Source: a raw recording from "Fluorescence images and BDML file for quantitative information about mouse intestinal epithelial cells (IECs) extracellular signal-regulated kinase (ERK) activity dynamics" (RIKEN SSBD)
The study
The authors image ERK activity in mouse small-intestinal epithelium, in a living mouse and in organoids, using the nuclear FRET sensor EKAREV-NLS. Organoid experiments pair a 5-frame baseline with a 30-frame run after TPA, EGF or a kinase inhibitor; only part of the collection is available.

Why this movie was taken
It is the run after adding 50 ng/ml EGF to an organoid in Matrigel already grown in EGF/Noggin/R-spondin medium, so not starved. EGF was added at about time 0; the exact delay is unknown, and no pre-addition frames are in this file. Left, grey: sensor brightness (CFP+FRET), showing nuclei. Middle: FRET/CFP ratio, blue (0.91, lower ERK activity) through cyan, green and yellow to red (1.51, higher), dimmed by brightness; the range is specific to this movie. Right: transmitted light, one plane. Two-photon imaging; fluorescence is a maximum projection of 3 planes 5 µm apart, with the ratio taken from the brightest plane. 30 frames, 60 s apart, 0 to 29 min; 0.636 µm/pixel before downsizing. Lightly smoothed; drift is not corrected, so nuclei may move or leave the planes. Channel order is inferred. Colour outside nuclei does not report ERK.

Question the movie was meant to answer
Does nuclear ERK activity change over time after extra EGF is added to an organoid already in EGF-containing medium, and if so, in which cells and when?

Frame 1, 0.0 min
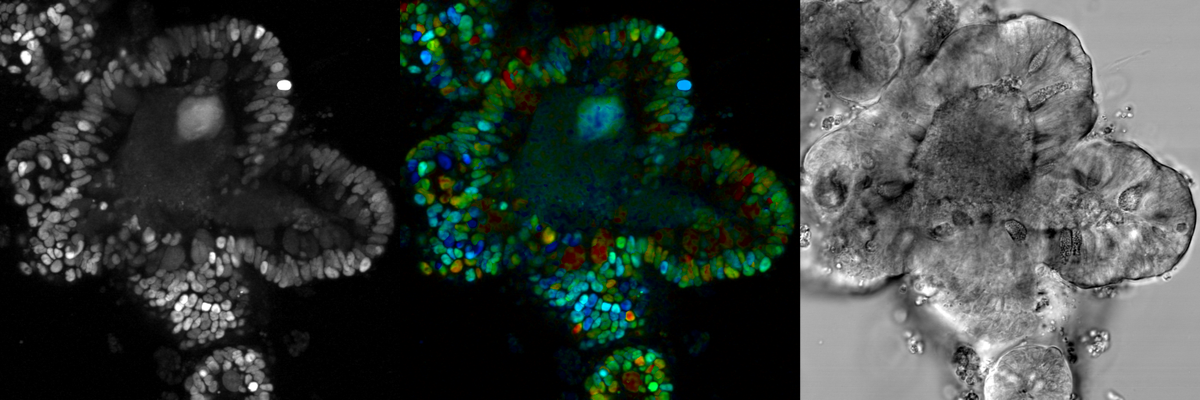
This is a mouse intestinal organoid, a closed single-layered epithelium whose cells face a shared lumen with their apical sides and the Matrigel with their basal sides. Buds around the central lumen correspond to crypts, where stem and progenitor cells normally divide among Paneth cells, while differentiated cells line the central region and are eventually shed into the lumen. The dark central lumen probably holds such debris.

EGF should arrive through the gel at the basal side, where EGFR drives Ras, Raf, MEK and ERK. Active ERK phosphorylates EKAREV-NLS in the nucleus, raising FRET/CFP. Because these cells already live in EGF, the experiment asks whether their receptors and pathway still have room to respond, or are saturated or adapted.

At this first time point ERK activity is already mosaic: low-, intermediate- and high-ratio nuclei sit side by side within single buds. Two buds cut in profile show mostly intermediate nuclei, whereas the bud seen face-on holds many lower ones with scattered high neighbours. Cell type, signalling history or brief ERK pulses could produce this. Dim high-ratio patches on the luminal side of some nuclei, and the lumen's glow, cannot be read as ERK. Without a pre-EGF frame, an early response may already be included.

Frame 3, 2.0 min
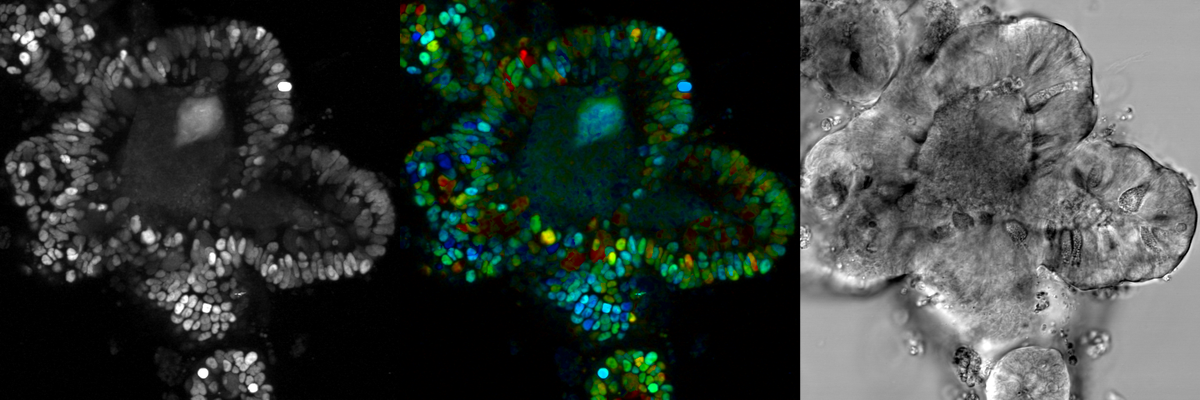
The organoid shows no coordinated ERK response in its first two minutes. Each bud keeps its mix of low, intermediate and high nuclei, and the face-on bud stays mostly low. Several recognisable cells hold their state: a very bright nucleus in the outer wall of the upper bud remains low, while one near that bud's neck remains high. Their stability suggests that part of the mosaic reflects lasting differences between cells rather than noise.

The delay is not yet evidence of saturation: EGF probably still has to diffuse through the Matrigel, and the receptor-to-ERK cascade itself takes minutes. Apparent changes are local. A fairly high nucleus beside the central lumen brightens and a low one appears in the lowest bud, while granular cells sharpen in transmitted light, so the tissue has probably shifted through the planes.

Large, dim, high-ratio bodies on the luminal side persist. Some could be dividing cells with sensor spread through the cytoplasm, where, from other work, CDK1 can also phosphorylate EKAREV; secretory-cell autofluorescence is another possibility.

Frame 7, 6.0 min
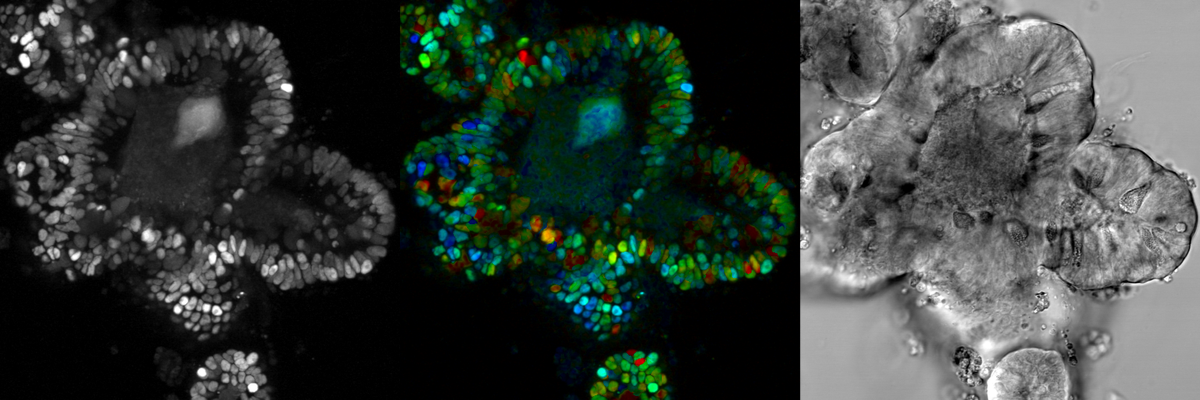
ERK activity is now rising in scattered single cells rather than across the epithelium. At the base of the face-on bud, a bright nucleus climbs from a sensor ratio of about 1.1 at 0 min to nearly 1.4 at 4 min and is already easing by 6 min. In the same bud one nucleus goes from intermediate to high between 2 and 4 min and stays high, and another at the opposite side rises more gradually, while most of their neighbours remain low. A nucleus in the lowest bud reaches the top of the range by 5 min. The bright nucleus beside the central lumen also increases slightly, yet the cell touching it stays among the lowest.

EGF should reach such close neighbours almost together, so the difference probably lies within the cells, in receptor level, feedback or pathway refractoriness. The timing would suit newly arrived EGF, but untreated organoids from the same study also show single nuclei rising and falling within 4 min, so such pulses do not require added EGF.

At 6 min a neighbour of the bright nucleus jumps from intermediate to high. It had been visible at an intermediate level for 5 min, and the right-hand bud's granular cells shifted focus mainly earlier, so this is probably a real activation.

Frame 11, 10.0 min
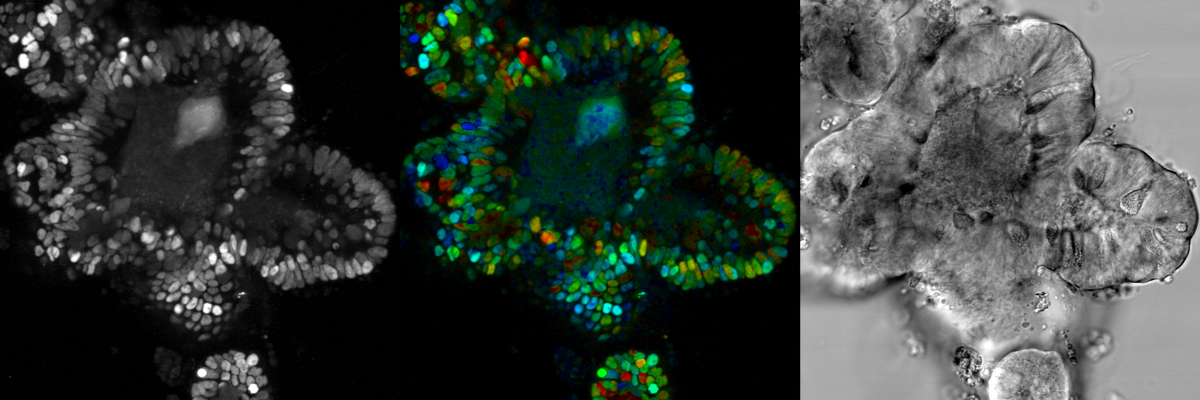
ERK activity edges upward only slightly on average, while single cells carry the clear changes. Nuclei followed from 6 to 10 min gain about 0.01 in sensor ratio, most evidently in the outer wall of the upper bud, where the gain is about 0.03. Several bright nuclei near the face-on bud's tip stay low, so the gain is not shared by all cells. The luminal debris does not rise with them, which argues against a general drift in the ratio. Small gains would fit EGF reaching a pathway already partly active, and partly restrained by feedback, in EGF-containing medium. Untreated organoids from the same study can rise as much within 4 min, however, so the link to EGF is only a possibility.

Single cells follow their own courses. In the lowest bud one nucleus climbs from about 1.27 at 6 min to the top of the range by 8 min and stays there, while a neighbour that was high from 5 to 8 min begins to fall. Near the bright, still-high nucleus beside the lumen, a neighbour peaks at 7–8 min and falls by 10 min, as in a brief ERK pulse ended by phosphatases and negative feedback. The low cell touching the bright nucleus never responds, so proximity to EGF alone does not set the response.

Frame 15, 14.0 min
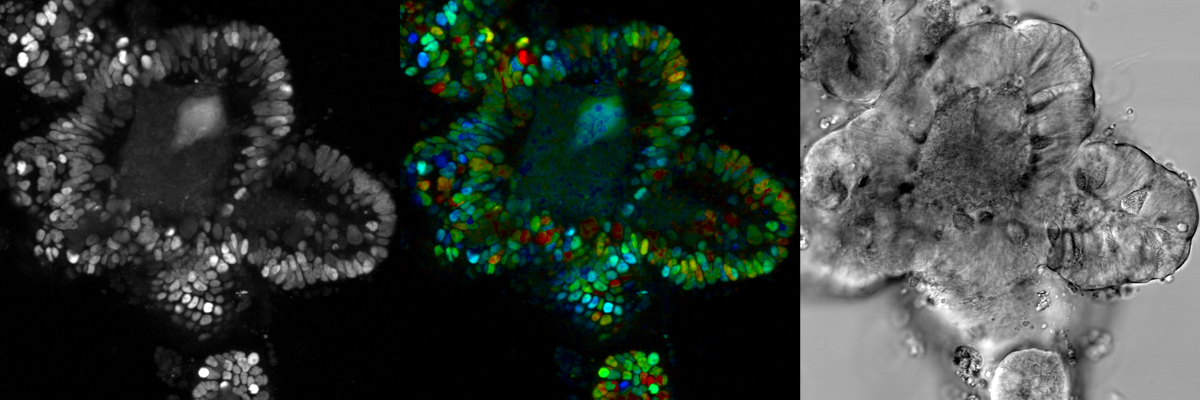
The epithelium shows no further collective rise in ERK activity; individual cells instead change in different directions. The bright nuclei at the face-on bud's tip stay low, while one upper-intermediate neighbour climbs steadily to high between 12 and 14 min. In the lowest bud, one nucleus falls from the top of the range at 10 min to about 1.2 by 14 min, as another a few cells away rises from about 1.26 to the top by 13 min and a third stays high between them. At the organoid's lower-left edge, one nucleus falls from upper-intermediate to middle levels as the cell touching it rises to high. Such opposite courses, in cells that should see similar EGF, suggest asynchronous pulses shaped by each cell's own activation and feedback, which extra EGF may or may not be promoting.

The bright nucleus beside the lumen rises further to a high level by 12 min, and its low partner stays low beside it. Afterwards the bright signal fades to less than half and broadens while its ratio stays high. Movement through the planes is the simplest reading, although sensor release at the start of mitosis could look alike.

The luminal debris has barely changed, so general ratio drift does not explain the small gain up to 10 min. Its link to EGF stays open.

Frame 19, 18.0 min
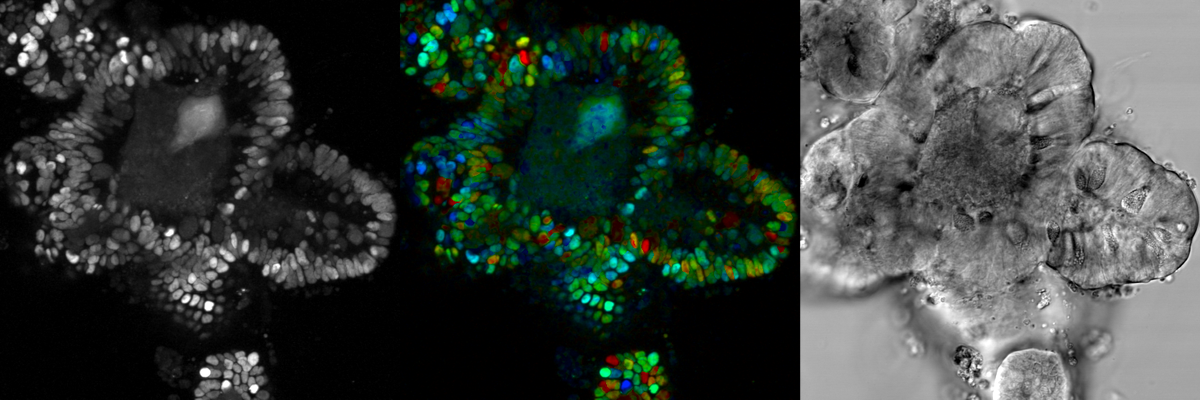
ERK activity still rises and falls cell by cell, with no new organoid-wide response to EGF. At the face-on bud's tip, two nearby nuclei decline toward middle levels over about 3 min, while most of their bright low neighbours barely change. In the lowest bud, one outer nucleus rises from about 1.27 at 14 min to the top of the range by 17 min, just as another, high since 13 min, begins to fall at 18 min. A very low nucleus sits among them unchanged. Phosphatases and negative feedback probably end such episodes while EGF should still be present.

Where the face-on and right-hand buds meet, two neighbouring nuclei stay at intermediate to upper-intermediate levels until 17 min, then turn high at 18 min. The luminal debris does not rise with them, so general ratio drift is not the cause. A local EGFR-ligand signal, known to couple neighbours in other epithelia [PMC8548211], could activate both, but so could coincidence. With only one high frame, and slight displacement between frames, replacement by other nuclei remains possible.

The high patch beside the central lumen shrinks, but its nuclei overlap and may be leaving the planes, so this is not clear inactivation.

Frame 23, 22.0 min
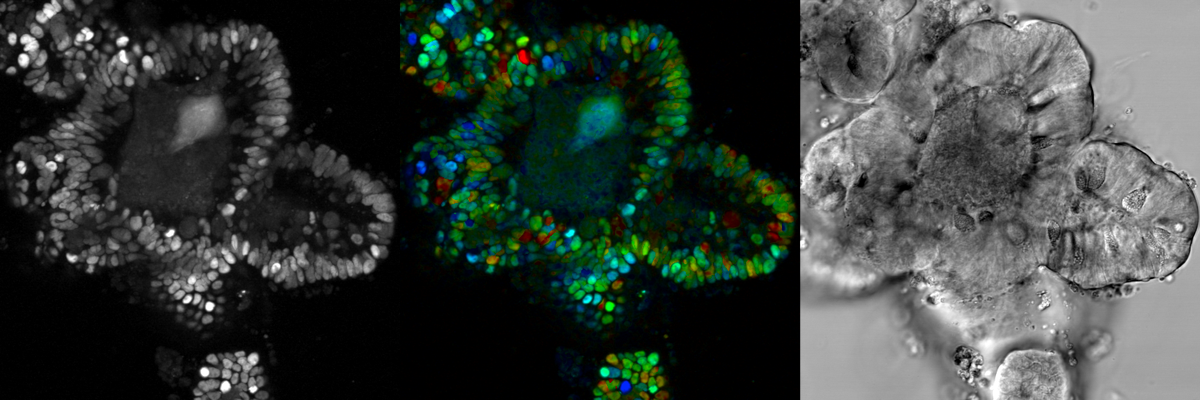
The paired activation at the junction of the face-on and right-hand buds now looks like a short, shared ERK pulse. One nucleus led at 18 min, its neighbour peaked about a minute later, and dimmer nuclei on the right-hand bud's side also turned high at 19–20 min. The pair drops to upper-intermediate levels by 21 min and loses its high state by 22 min. Linked rises and falls at steady positions make chance replacement by other nuclei unlikely, and a local ligand signal or a common state more plausible, though coincidence remains possible. Because extra EGF should still be present, phosphatases and negative feedback probably ended the pulse.

Elsewhere, ERK activity eases in some cells. In the lowest bud two recognisable nuclei leave the top of the range between 19 and 22 min, one after about 6 min of high activity and one after about 12, so episode length differs between cells. Isolated high nuclei in the upper bud's outer wall also fade. The luminal debris does not fall in ratio, and the granular cells stay in focus, so neither drift nor a large focus shift easily explains the declines. The high nucleus near the upper bud's neck persists, so brief pulses coexist with longer-lasting activity. One bright face-on nucleus instead creeps from about 1.12 to 1.19. No organoid-wide EGF response appears.

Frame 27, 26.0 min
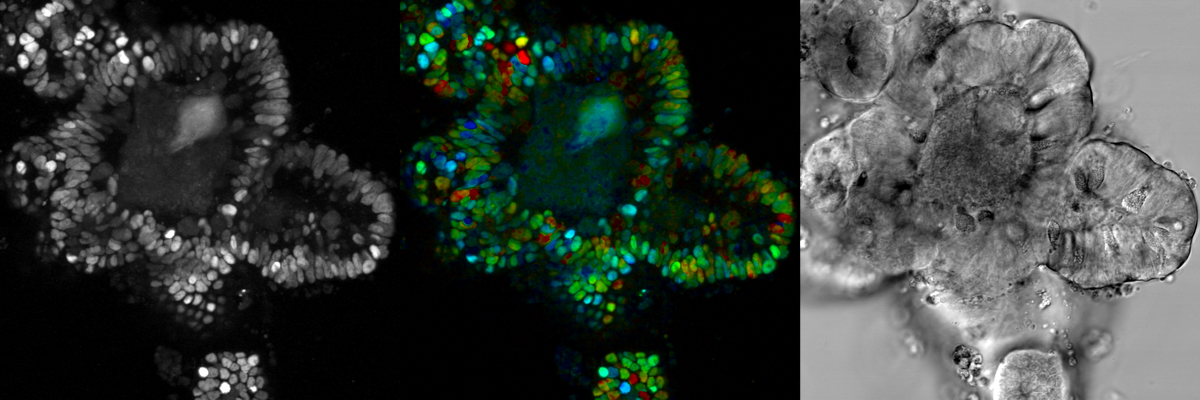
ERK activity now shifts slightly upward across the tissue, although single cells still change asynchronously. From 22 to 26 min about one followed nucleus in five rises clearly and one in eleven falls, a mean gain of about 0.02 in sensor ratio, roughly twice the change in the luminal debris. Low nuclei in the face-on bud gain about 0.04, more than in any earlier 4-min interval, and one bright nucleus at its tip reaches about 1.28 at 25 min after holding near 1.05 until 14 min. The gain is small, long after EGF should have arrived, and no larger than untreated organoids in this study can show in 4 min, so it cannot be called an EGF response.

Around the persistently high nucleus near the upper bud's neck, more nuclei reach high levels by 26 min, forming a small group. In the lowest bud, one nucleus rises sharply at 23 min and stays at the top of the range, so the easing at 22 min was not a lasting shutdown of the pathway. Next to it a bright nucleus stays at the bottom of the range until 25 min and then begins to rise at 26 min, with its outline unchanged. Local coupling could contribute, as could each cell's own release from feedback.

The right-hand bud's granular cells, probably Paneth cells, keep their shape and granules, so no gross secretory discharge is visible.

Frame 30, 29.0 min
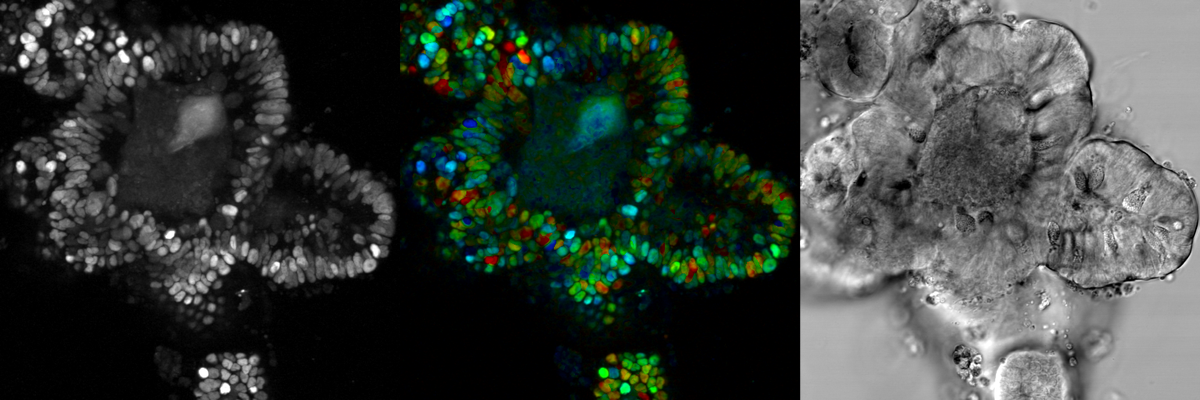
ERK activity ends the run still mosaic, with single cells turning over rather than the epithelium converging on one level. In the lowest bud, the nucleus held at the bottom of the range until 25 min reaches about 1.2 by 27 min and stays intermediate, while its high neighbour falls from the top of the range to about 1.3 by 29 min. Another nucleus there, already high once at 8–10 min, climbs again to about 1.35, so a cell can be reactivated within about 20 min. In the face-on bud one nucleus rises from about 1.27 to 1.45. On the organoid's left flank, touching nuclei are high from 26–27 min with low nuclei close by. The long-lasting high nucleus near the upper bud's neck eases slightly by 29 min while the nucleus beside it stays high. The granular cells hold their position and focus, so a large focus shift is unlikely to explain these differences.

Over 29 min the epithelium gains only about 0.04–0.05 in mean ratio, slowly and unevenly, while the luminal debris gains about 0.01–0.02. That is far from a synchronous activation, and untreated organoids in this study can gain about 0.03 or more in 4 min. Pathways already near their steady response to EGF, with feedback limiting each pulse, would fit, but without baseline frames this movie cannot show whether EGF altered pulse frequency or caused an earlier jump.

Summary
The organoid is a closed epithelium with crypt-like buds. EGF should reach its basal receptors through the Matrigel and activate Ras, Raf, MEK and ERK, while phosphatases and negative feedback oppose the signal. EKAREV-NLS reports the balance in each nucleus.

ERK activity was already mosaic at 0 min, and no coordinated response appeared by 2 min. Single cells rose between 2 and 6 min. The tissue mean edged up by about 0.02 by 10 min, held until about 22 min, then edged up by about another 0.02. Neighbours changed in opposite directions at 10–14 min, and two neighbouring cells shared a high episode at 18–20 min that ended by 22 min. A nucleus near the upper bud's neck stayed high almost throughout. The mosaic persisted at 29 min.

The lowest bud moved through the planes mainly in the first few minutes. From about 6 min most of its nuclei can be followed one by one, and they give the clearest pulses: separate cells were high at about 5–9, 7–11, 12–19, 16–21 and 23–27 min, and another from about 9 to 22 min.

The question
The movie answers this partly. Nuclear ERK activity does change over time, in scattered cells of several buds and at different moments, mostly as episodes of about 5–8 min. There is no synchronous organoid-wide activation. A slow net gain of about 0.04–0.05 in sensor ratio, within a displayed range of 0.60, accumulates over 29 min; luminal debris gains about 0.01–0.02, so drift explains only part of it.

Whether EGF caused any of these changes is not answered. This file has no pre-addition frames, and untreated organoids from the same study also show mosaic activity, single-cell pulses and, in most runs, a comparable upward shift within 4 min. An earlier jump and altered pulse frequency cannot be judged. Cell types are unmarked, and some nuclei moved through the planes. Near-steady signalling in EGF-containing medium is plausible, but receptor saturation is not demonstrated.

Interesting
1. Lasting high and low states sit close together: the neck nucleus stays high, several bright face-on nuclei stay low for most of the run, and a very low nucleus in the lowest bud switches to intermediate within about 2 min at 26–27 min. This could reflect cell type, receptor level or feedback strength. I am fairly confident of the states, but not of their cause. Tracking nuclei in 3D, then staining the same cells for Paneth, stem and differentiation markers and EGFR, would test this.

2. Two neighbouring cells near the face-on and right-hand buds' junction were high together at 18–20 min, one about a minute after the other, with dimmer nuclei joining at 19–20 min. Local EGFR-ligand release could couple them; coincidence or shared history is possible. My confidence in coupling is low, from one group. Testing needs faster 3D imaging, neighbour correlations against shuffled positions, and ADAM17 or EGFR inhibition.

3. Large, dim, high-ratio bodies on the luminal side were prominent at 0 min and fewer later. They could be mitotic cells with dispersed sensor phosphorylated by CDK1, or autofluorescent secretory cells. I am unsure, since focus changed most in the first minutes. A histone marker, Paneth staining, a phospho-dead sensor and sensor-free organoids would separate these.

